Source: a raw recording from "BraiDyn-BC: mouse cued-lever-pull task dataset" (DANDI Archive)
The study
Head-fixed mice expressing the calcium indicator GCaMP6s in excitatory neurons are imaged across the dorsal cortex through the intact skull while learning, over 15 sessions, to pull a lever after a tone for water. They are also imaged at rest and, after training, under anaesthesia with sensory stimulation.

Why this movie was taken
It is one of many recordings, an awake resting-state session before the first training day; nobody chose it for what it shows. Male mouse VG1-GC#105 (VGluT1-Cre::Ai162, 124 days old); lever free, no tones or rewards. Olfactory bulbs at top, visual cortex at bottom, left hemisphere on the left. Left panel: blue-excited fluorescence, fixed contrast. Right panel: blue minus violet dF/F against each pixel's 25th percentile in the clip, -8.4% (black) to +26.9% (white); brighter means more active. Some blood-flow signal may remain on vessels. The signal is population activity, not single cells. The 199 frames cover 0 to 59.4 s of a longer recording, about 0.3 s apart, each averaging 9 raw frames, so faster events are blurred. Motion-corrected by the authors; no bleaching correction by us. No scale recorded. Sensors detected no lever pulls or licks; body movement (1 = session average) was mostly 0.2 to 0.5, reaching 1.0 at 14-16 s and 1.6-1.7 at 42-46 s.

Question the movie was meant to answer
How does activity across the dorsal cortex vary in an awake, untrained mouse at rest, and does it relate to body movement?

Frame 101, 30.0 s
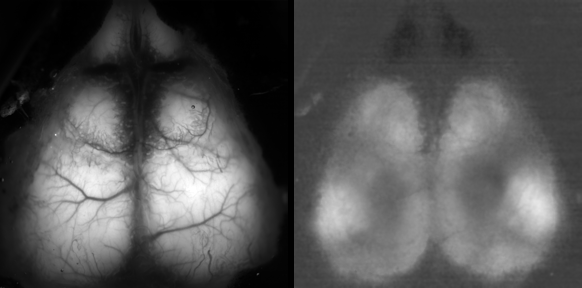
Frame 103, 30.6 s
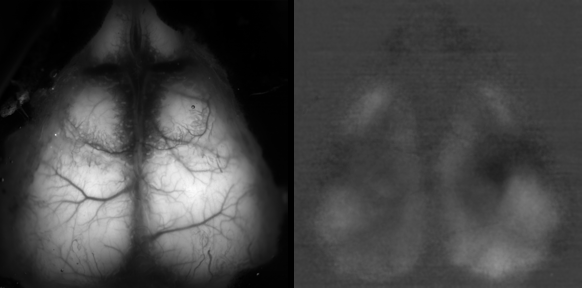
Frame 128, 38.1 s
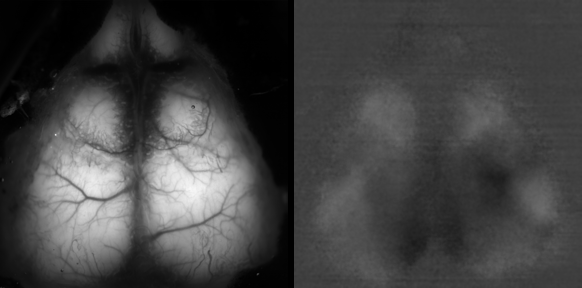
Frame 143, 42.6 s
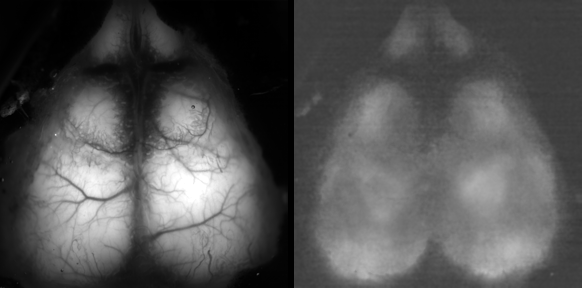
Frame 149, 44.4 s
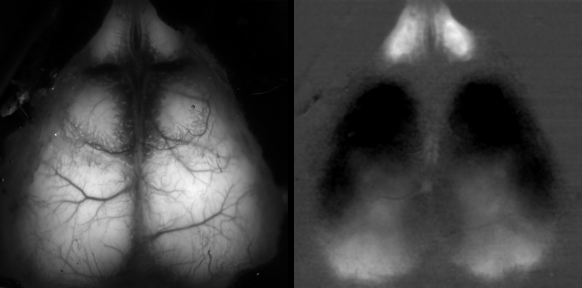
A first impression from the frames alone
The bulbs often fall below baseline when the paired cortical network peaks, and rise just before it falls. Seen: the bulbs are low at 28.8, 30.0, 53.1 and especially 57.6 s, when medial frontal and posterolateral cortex are strongly active. They are back above baseline by 58.8 s, when medial frontal cortex is below its own baseline. The summary gives a bulb lead of 0.3-0.6 s (r = -0.6 outside bouts). The below-baseline bulb phase means this is two-way opposition, not only bulb bursts. Inference: sniffing or a neuromodulatory input could drive bulb output while desynchronising cortex, or cortical feedback could suppress the bulb. Counterexample: bulbs and pair are raised together at 50.7 s.

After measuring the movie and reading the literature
Bulb rises precede cortical dips in one mouse
In one minute from one quiet resting mouse, rises in olfactory-bulb activity came on average about 0.4 s before a drop in two linked cortical regions, but none of five other movies (three other mice, and the same mouse twice) showed the same strong opposition.

What cannot be tested comes first: this session has no video, respiration is not in the clip, and the 30 Hz recording was not available, so cause and mechanism are untested. The repeat test that could be run went against the finding: 0 of 5 other movies.

What is seen, in one minute of one mouse: when bulb calcium swells, a bilateral medial frontal and posterolateral pair dims, with the bulb ahead on average. The correlation is -0.66 and -0.67 at 0.3 and 0.6 s bulb lead. Removing any one surge leaves -0.65 to -0.68; removing all six leaves -0.47 and -0.41 on fewer frames. The average lead is about 0.4 s, but by event the bulb led in 2 of 6 surges, tied in 2, followed in 2.

Processing is an unlikely source. Blue light alone gives -0.55; the estimated violet change is below 1% and the image is still. Coarser averaging at every offset preserves the opposition, and removing a small scattered-light signal leaves -0.61. Events faster than 0.3 s are blurred, and one excerpt may not represent the session. The 25th-percentile zero does manufacture 'below baseline': about a quarter of frames must be negative. Of seven runs below -1%, one is deep. Within the bulb's low half, one of three lags is significant, uncorrected. Two-way opposition is suggestive only.

The other movies show mainly positive coupling with cortex leading 0.3-0.9 s. Later negative lobes exceed surrogates in 2 of 5, both in task. In quiet frames none is significant, although one resting mouse reaches -0.39 (p 0.07); none has any sizeable share of cortex opposing the bulb at 0.3 s. Fewer quiet frames make these tests weaker.

Bulb activity rises with body load in 6 of 6 movies, and the pair falls with load only here. I favour, as inference, brief arousals with sniffing acting on both. Against this, controlling for load leaves -0.66, and the cross-movie sign match loses significance without this clip (p 0.19). A lagged regression favours bulb to cortex but is significant both ways. Visual cortex precedes the bulb only when movement bouts are included.

The nearest paper opened, the source, has bulb following pupil in one task session. What remains new is a lagged negative relation at rest in 1 of 3 resting mice, a lead for the dataset's still sessions with video, not a general rule.

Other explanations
(a) Chance alignment or an individual peculiarity of this mouse or minute (about 25%): for - 0 of 5 repeats, about six surges; against - surrogates and leave-one-surge-out.
(b) Bulb-to-cortex influence (about 10%): for - 0.4 s average lead, lagged regression stronger bulb to pair (F = 20.3) than pair to bulb (F = 3.7, p = 0.01, still significant); against - 2 of 6 surges lead, the bulb trace is smoother (autocorrelation 0.94 versus 0.67), 0 of 5 repeats.
(c) Cortical feedback suppressing the bulb (about 5%): predicts cortex leading, but the average lead is the bulb's.
(d) Different sensor or population smoothing in bulb and cortex shifting the lag (about 5%): not testable here; would alter the lead, not the opposition.
(e) Processing artefact (about 5%): blue alone shows it; estimated violet change in the bulb under 1% in every surge and dip; motion at most 0.05 px. A dark corner does correlate with the pair (r = 0.59) and with the bulb (-0.31 at 0.6 s), probably scattered light, but its SD is 0.07% against 4.9% and regressing it out leaves -0.61.

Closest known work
Nearest opened: PMC12307678 (opened in part): same dataset; bulb follows pupil in one task session. New here: negative, lagged relation at rest in one clip.
PMC11209646 (passages): arousal coupling varies in sign over cortex, slightly negative in lateral motor cortex for voltage, negative in frontal cortex for haemodynamics; no bulb in passages read.
PMC6893036 (passages): oxygenation of frontal cortex and bulb both rise in locomotion and follow respiration; oxygen, not calcium, and same sign.
PMC8786964 (passages): breathing phase modulates prefrontal UP/DOWN onsets even after olfactory deafferentation; a shared timing source, on the breath-cycle scale.
PMC3610170 (passages): awake bulb-output calcium is shaped by sniffing; no cortex.
PMC7758730, PMC5883328 (passages): cortical desynchronisation with engagement, area-dependent arousal effects; no bulb in passages read.

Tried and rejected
Violet-subtraction, motion and clipping artefacts: rejected. Scattered light: present but tiny. Display averaging: pooling 2, 3 or 5 frames keeps -0.6 to -0.76 at the strongest lags for every bin offset; finer than 0.3 s is untestable. Percentile zero: cannot change a correlation but does create the 'below baseline' label. Movement bouts as sole cause: rejected. A fixed antagonism in all states: rejected, positive in others. Misplaced ROIs as the reason for 0 of 5: unlikely, block search found 0% of cortex below -0.4 at 0.3 s lead in quiet frames. The same measure finds strong positive coupling in other movies, so it is sensitive. The last literature search was refused (quota), so the absence from print is weakly tested.

